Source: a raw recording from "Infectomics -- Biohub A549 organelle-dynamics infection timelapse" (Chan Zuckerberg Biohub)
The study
The archive holds live imaging of A549 human lung adenocarcinoma cells carrying fluorescent reporters, uninfected or infected with Zika or dengue virus, on Mantis, a combined label-free and light-sheet microscope.

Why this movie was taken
It is one of 9 fields of the dengue condition (MOI 5, well B4); uninfected control fields come from well C3. The collection allows infected and control cultures to be compared over time. Fields of one well can overlap, so they are not independent replicates. Top panel: fluorescence, green = H2B (nucleus), magenta = CAAX (plasma membrane). Bottom panel: label-free phase of the same field, one plane. No channel reports which cells are infected. There are 44 frames, 27.9 min apart, from 4.5 h to 24.5 h after infection (taking the archive's 'hours post perturbation' as the first frame); virus was added before filming. Scale 0.201 µm per pixel. Fluorescence is a projection that may not span the cells' whole depth, shown at fixed contrast with gamma 0.7; the brightest parts can saturate. Bleaching, drift and focus are not corrected. The field was not chosen for what it shows and may be uneventful.

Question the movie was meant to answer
Do the nuclei, plasma membranes and overall form of the cells change between 4.5 and 24.5 h after dengue virus is added, and if so, how and when?

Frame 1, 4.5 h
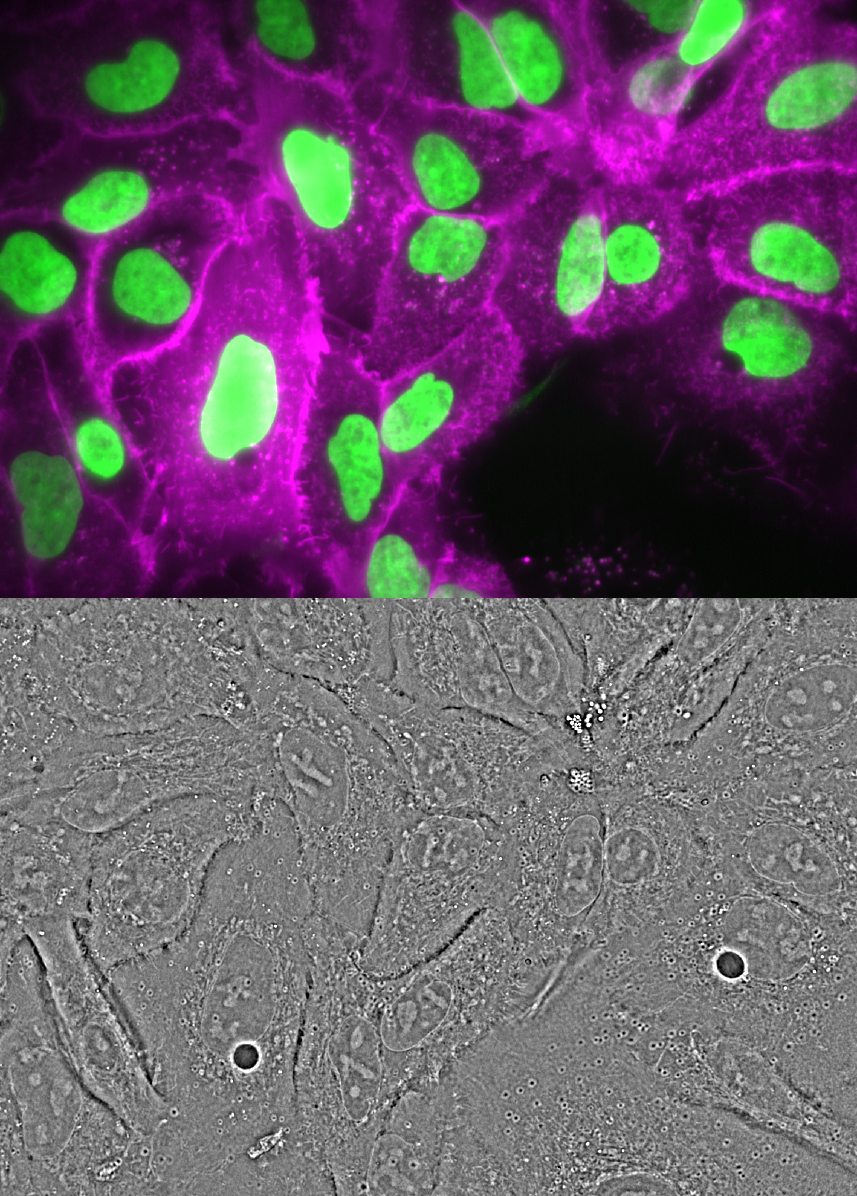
A549 cells, a lung adenocarcinoma line, form a flat epithelial sheet in which neighbours meet at shared borders. H2B is built into chromatin, so it reports nuclear shape, compaction and division. CAAX is a lipid-anchored tag that marks the plasma membrane and some internal membranes. In other work, dengue enters by endocytosis, releases its RNA from acidified endosomes, and translates and replicates it on remodelled ER membranes. New virions leave through the Golgi, generally from about half a day onward. The experiment asks whether this cytoplasmic cycle, and the stress and interferon responses to it, eventually alter nuclei, membranes or cell form.

At 4.5 h the cells look healthy and spread. Their nuclei are in interphase, with smooth or mildly lobed outlines, and phase shows distinct nucleoli; none is clearly mitotic or fragmented. CAAX outlines continuous contacts and short surface protrusions, probably microvilli or filopodia, while its puncta are probably endocytic vesicles. Reporter levels differ widely between cells, most likely through unequal expression. The apparent gap in the sheet is not empty: phase shows cytoplasm and at least one nucleus there, so those cells carry little or no reporter. This state fits early infection but cannot show which cells are infected.

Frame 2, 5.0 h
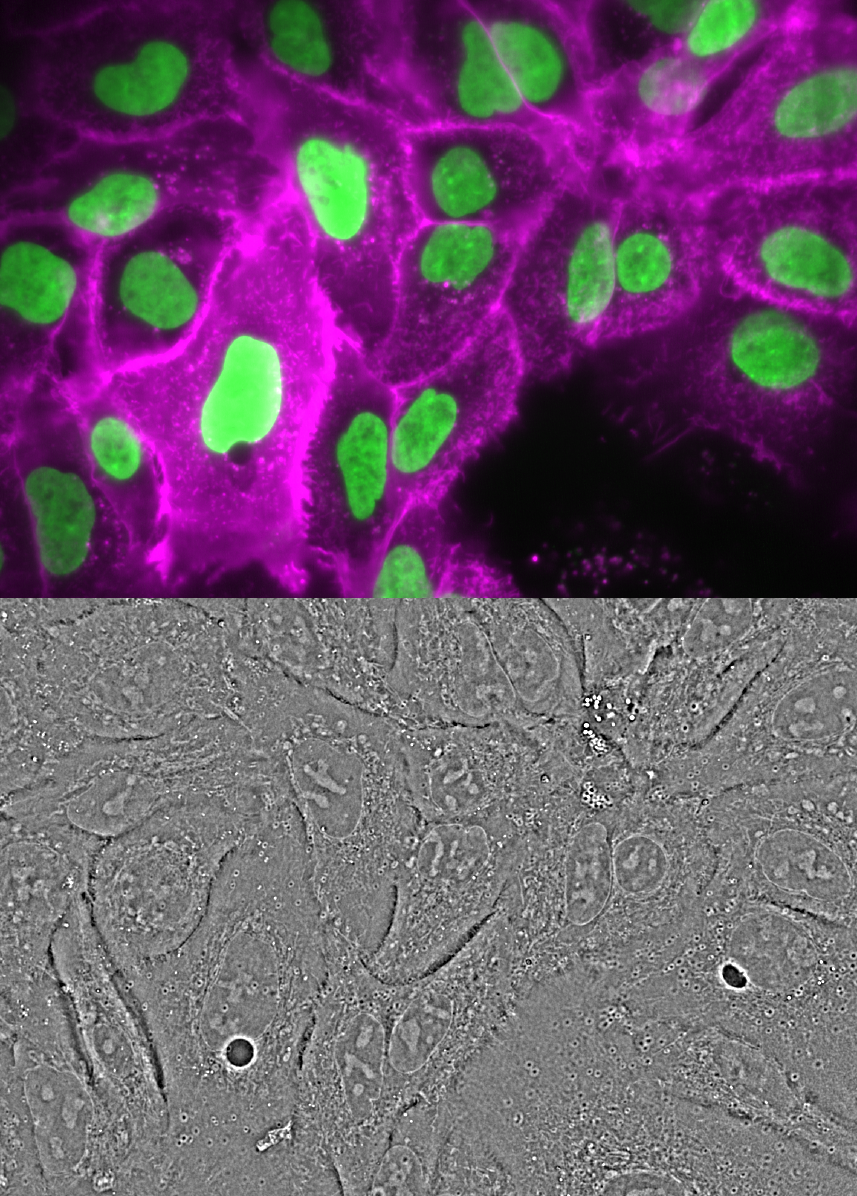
The sheet stays in interphase and intact over these 28 minutes, with no mitosis, rounding or chromatin fragmentation. What changes is local mechanics: nuclei are yielding to large round bodies beside them. In the brightest-H2B cell, the shallow dent at one end of the nucleus becomes a distinct rounded notch. Phase places a dark sphere there, and the spot lacks both H2B and CAAX. In the cell bordering the low-reporter area, the reverse happens: a similar body becomes smaller and oval, and the indented nucleus recovers a smooth outline. The chromatin and lamina therefore appear to bend and recoil elastically rather than suffer lasting damage.

These bodies are probably fluid-filled vacuoles, such as macropinosomes or swollen endosomes, since their phase contrast is opposite to that of dense nucleoli. Lipid droplets are not excluded. Two such cells cannot be tied to dengue. Stronger CAAX at several borders may reflect membrane ruffling or overlap, but a focus shift could also produce it.

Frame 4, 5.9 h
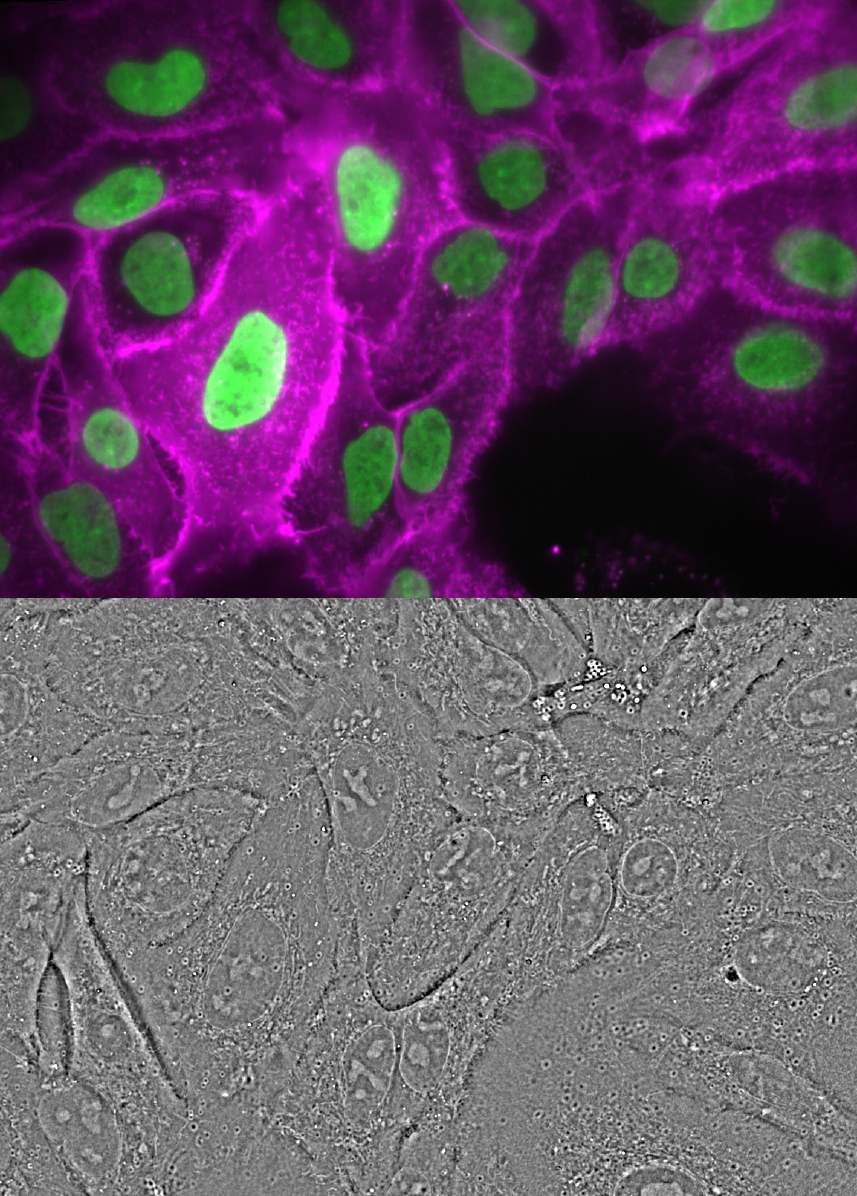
The large vacuoles prove short-lived, and the nuclei beside them spring back. In the brightest-H2B cell the sphere is gone by 5.4 h and the notch has closed. The body in the cell at the low-reporter area keeps shrinking to a small dark remnant. Loss within 28 minutes favours fluid-filled compartments that empty or fuse, such as macropinosomes, over lipid droplets, and supports elastic nuclear bending.

The sheet is also rearranging. Several cells in its upper middle shift roughly 6-11 µm in an hour while others barely move, so this is not only drift. Near the small-nucleus cell, neighbours pull apart: a lens-shaped gap opens, bridged by thin CAAX strands that are probably retraction fibres or surviving adhesions. Local actomyosin tension and migration could produce this, with no need for infection.

Chromatin stays in interphase. H2B dims across most nuclei, probably from bleaching or focus; texture emerging in the brightest nucleus fits less saturation rather than chromatin reorganisation.

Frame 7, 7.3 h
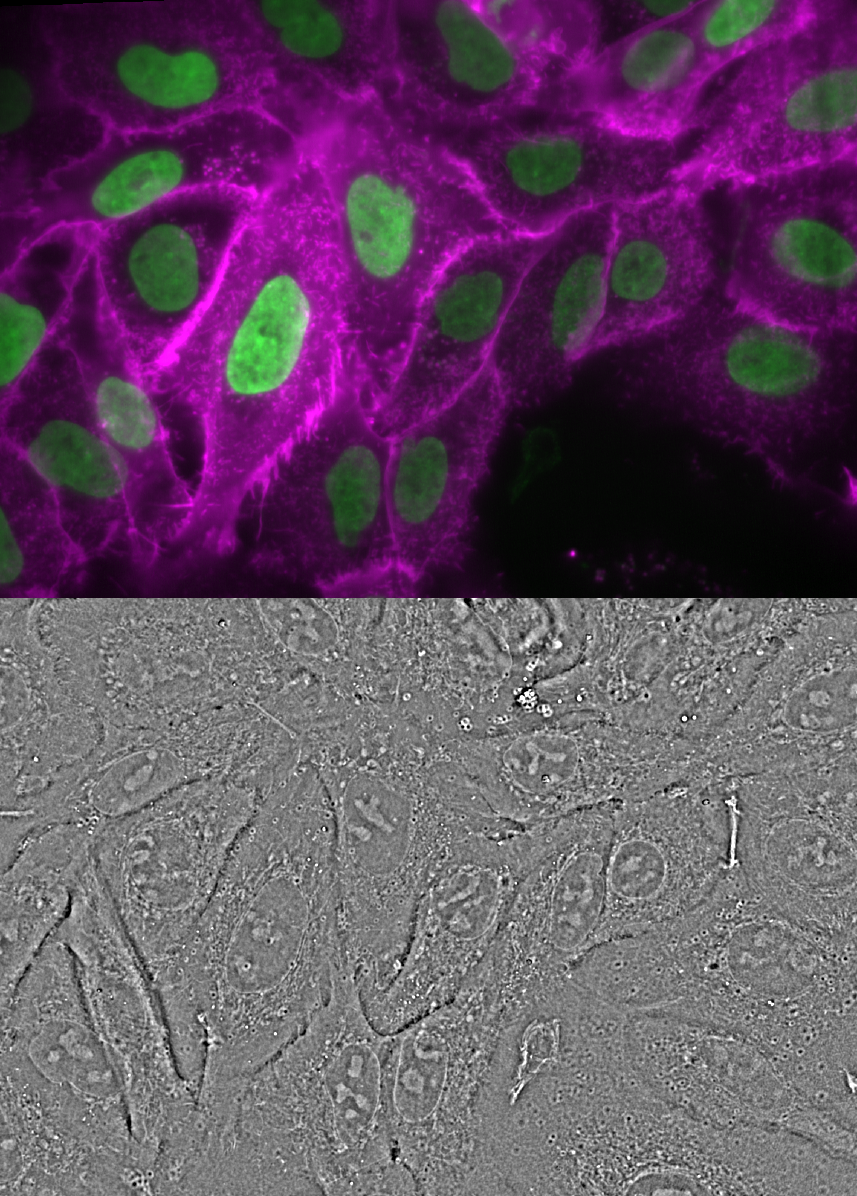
The field's first mitosis begins in a cell at the upper edge. Its nucleus stays smooth and in interphase, pressed against a lobed neighbour, until 6.4 h. By 6.8 h its H2B has condensed into a spiky tangle of chromosomes inside a smooth, rounding CAAX outline. At 7.3 h the cell is thick and strongly CAAX-bright with only faint H2B in view, so its division cannot yet be scored.

Around it the sheet keeps remodelling by traction and local retraction. The cell with the brightest H2B draws in its lower flanks between 5.9 and 6.4 h, then tapers downward; its margin becomes a fringe of fine CAAX processes, probably retraction fibres left on adhesions. The lens-shaped gap beside the small-nucleus cell closes by 6.8 h, while a second gap, on the side facing the brightest cell, widens and is crossed by strands. The small-nucleus cell narrows into a spindle and its round nucleus turns oval along the same axis, suggesting that cytoskeletal tension reaches the chromatin.

The vacuole remnant at the low-reporter area persists as a spot little more than 1 µm across. The angular, faintly fluorescent body over that area is probably debris, not a dying nucleus. Other nuclei stay in interphase, and nothing here is specific to dengue.

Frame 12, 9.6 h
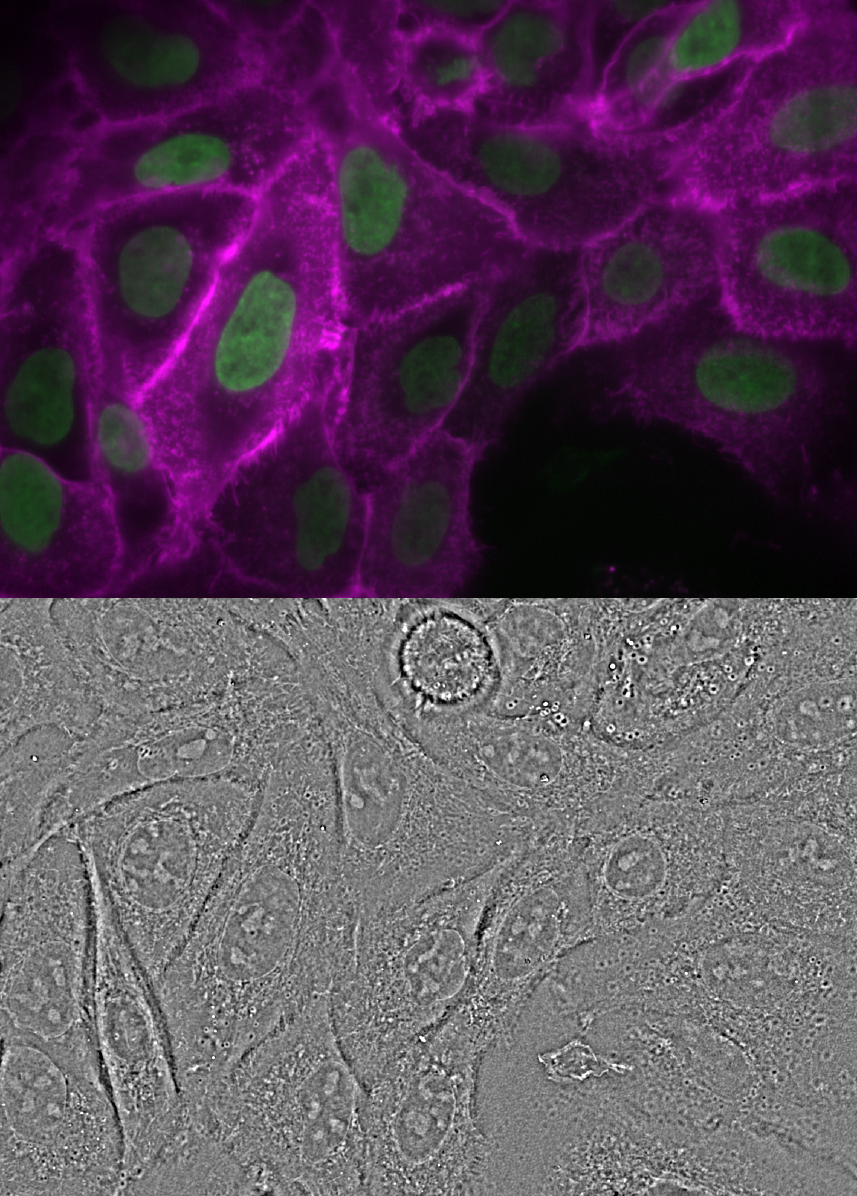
Division is now the main event at the upper edge: one mitosis finishes and another starts beside it. The cell with condensed chromosomes at 6.8 h is two cells by 7.8 h, each with an H2B-filled nucleus and separated by a sharp CAAX border; the daughters flatten and their lobed nuclei spread as chromatin decondenses. By 9.2 h their lobed neighbour has rounded within one 28-minute step, and it stays a sphere about 15 µm across at 9.6 h. Its H2B has shrunk from a spread nucleus to a small irregular bar, resembling a metaphase plate, while spiky CAAX processes around it are probably retraction fibres. An early dying cell could look similar, but there is no blebbing or fragmentation; separation into two chromatin masses would settle it.

The sheet also repairs itself. The brightest-H2B cell spreads punctate, ruffled membrane toward the small-nucleus spindle, and the gap between them largely closes by about 8.7 h. On its opposite flank, tangled CAAX strands mark a contact still being remodelled. H2B and CAAX dim together, favouring bleaching. Dividing cells amid motile neighbours show no dengue-specific damage.

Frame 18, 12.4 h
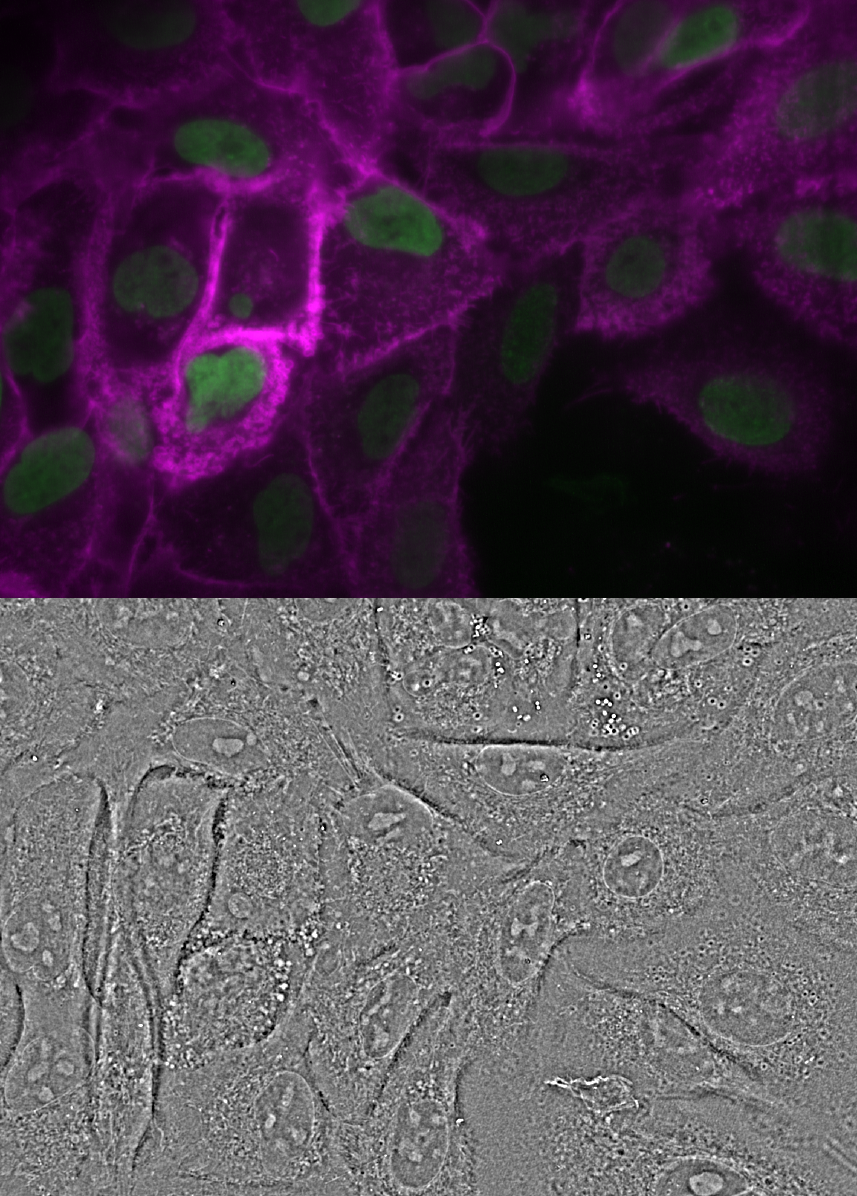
The cell with the brightest H2B divides its cytoplasm but does not share out its chromosomes. It stays in spread interphase until 10.5 h. By 11.0 h it is a sphere with clumped chromosomes, held by radiating CAAX retraction fibres. By 11.5 h it has split into two bodies, with nearly all the H2B in the lower one. As they respread, the lower daughter forms one large lobed nucleus, while the upper holds only a round H2B body about 4 µm across, probably a micronucleus made from a few stray chromosomes. A one-sided or monopolar spindle, or mitotic exit before the chromosomes separated, could explain this. The blebs at 11.5-11.9 h fit turbulent cortical contraction at mitotic exit, since both daughters flatten rather than fragment.

The rounded cell at the upper edge was indeed mitotic: by 10.1 h it is two H2B-containing daughters, which then flatten.

Chromosome missegregation is common in aneuploid cancer lines, and imaging light can add to it, so one case cannot be blamed on dengue.

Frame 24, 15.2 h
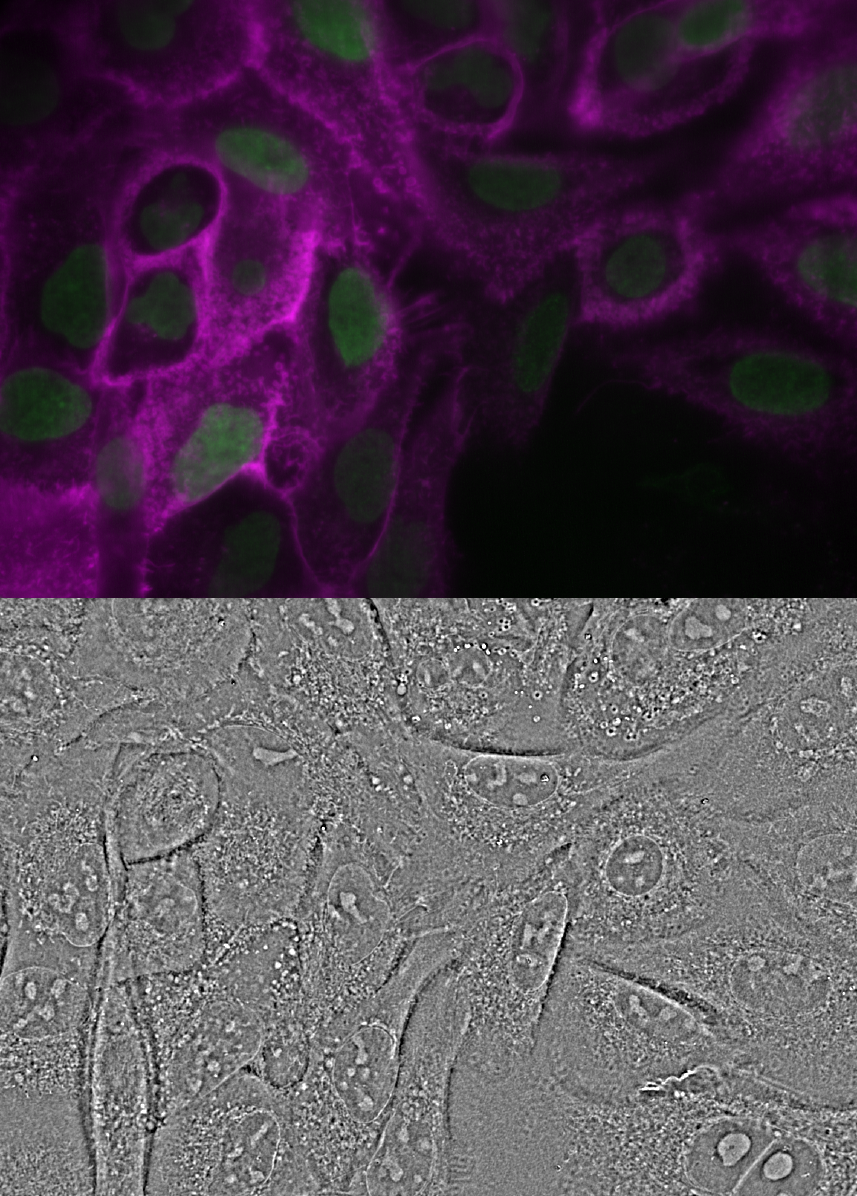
The sheet is still dividing, and this time the chromosomes are shared out. The dim-H2B cell beside the micronucleated daughter is in spread interphase at 12.4 h, round with a ragged chromosome mass at 12.9 h, and two cells, each with H2B, by 13.3 h. Cleavage thus follows rounding within about an hour. Both nuclei then enlarge into lobed forms as chromatin decondenses, while the daughters respread slowly and still have tall, rim-like CAAX borders at 15.2 h.

The earlier unequal division is survived so far. The H2B-rich daughter smooths its lobed nucleus into an oval. Its sister stays attached, and its small H2B body swells to about 5-6 µm and fades, probably by decondensing and importing protein through a working envelope.

The cell on their far side retracts, turning its nucleus and leaving fine CAAX fibres. A CAAX-rimmed body without H2B appears by the H2B-rich daughter, perhaps a bleb or large vacuole. These divisions argue against a general mitotic block, but the infection status of these cells is unknown.

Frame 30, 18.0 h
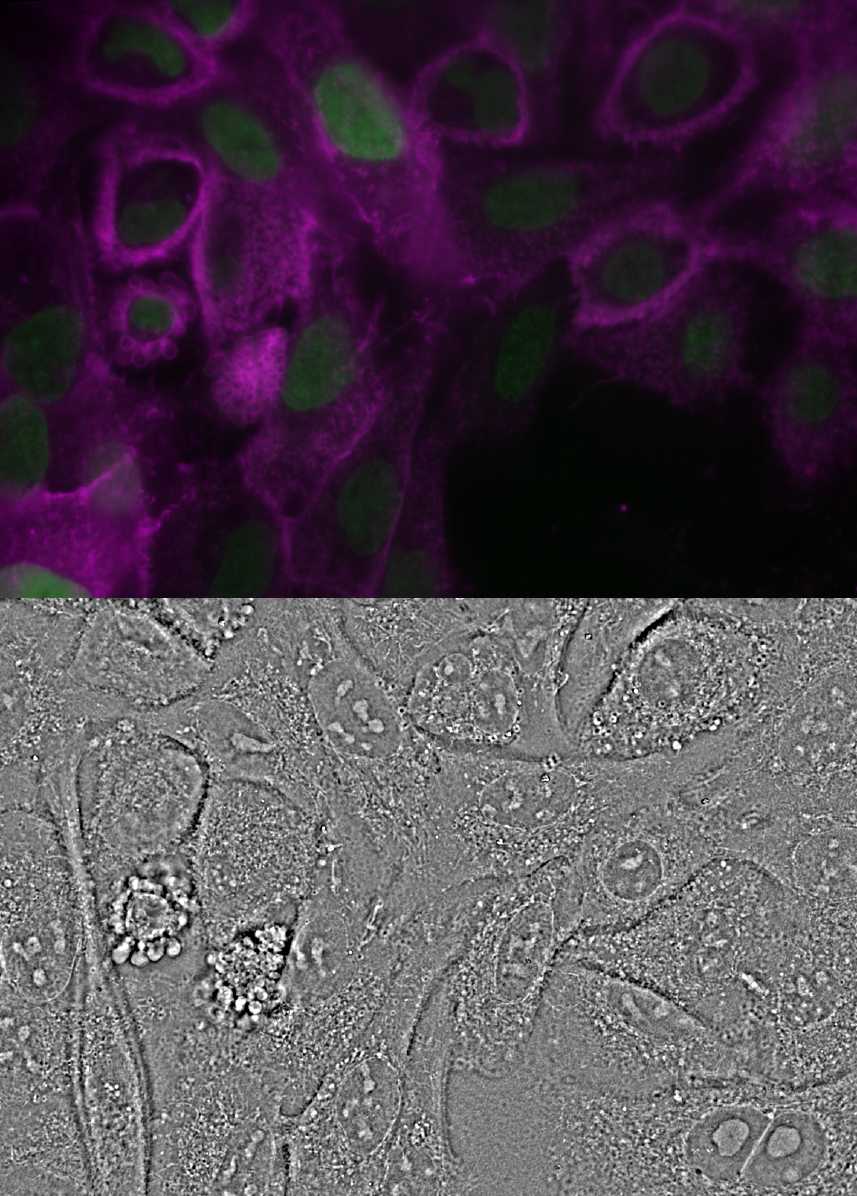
Cell death begins here while division continues. The H2B-rich daughter of the unequal mitosis stays spread until 17.1 h. By 17.5 h it has collapsed, with compacted chromatin, phase-visible blebs and CAAX strands left on the substrate. By 18.0 h it is a blebbed, CAAX-bright mass without clear H2B, through nuclear breakdown or because the chromatin left focus. The lower daughter of the later, balanced division follows by 18.0 h, its shrunken nucleus ringed by blebs. Unlike the earlier mitotic blebbing, this occurs in interphase cells that detach, so apoptosis is most likely, executed by caspase-driven actomyosin contraction.

Both sisters remain spread, including the micronucleated one. Chromosome imbalance could explain the first death but not readily the second; dengue, light damage or signals between neighbours are all possible.

Elsewhere, a cell beside the low-reporter area has a metaphase plate at 16.1 h, separating chromatids at 16.6 h and two daughters by 17.1 h. An upper-left cell rounds at 17.1 h and is dividing by 17.5 h, so death is local rather than sheet-wide.

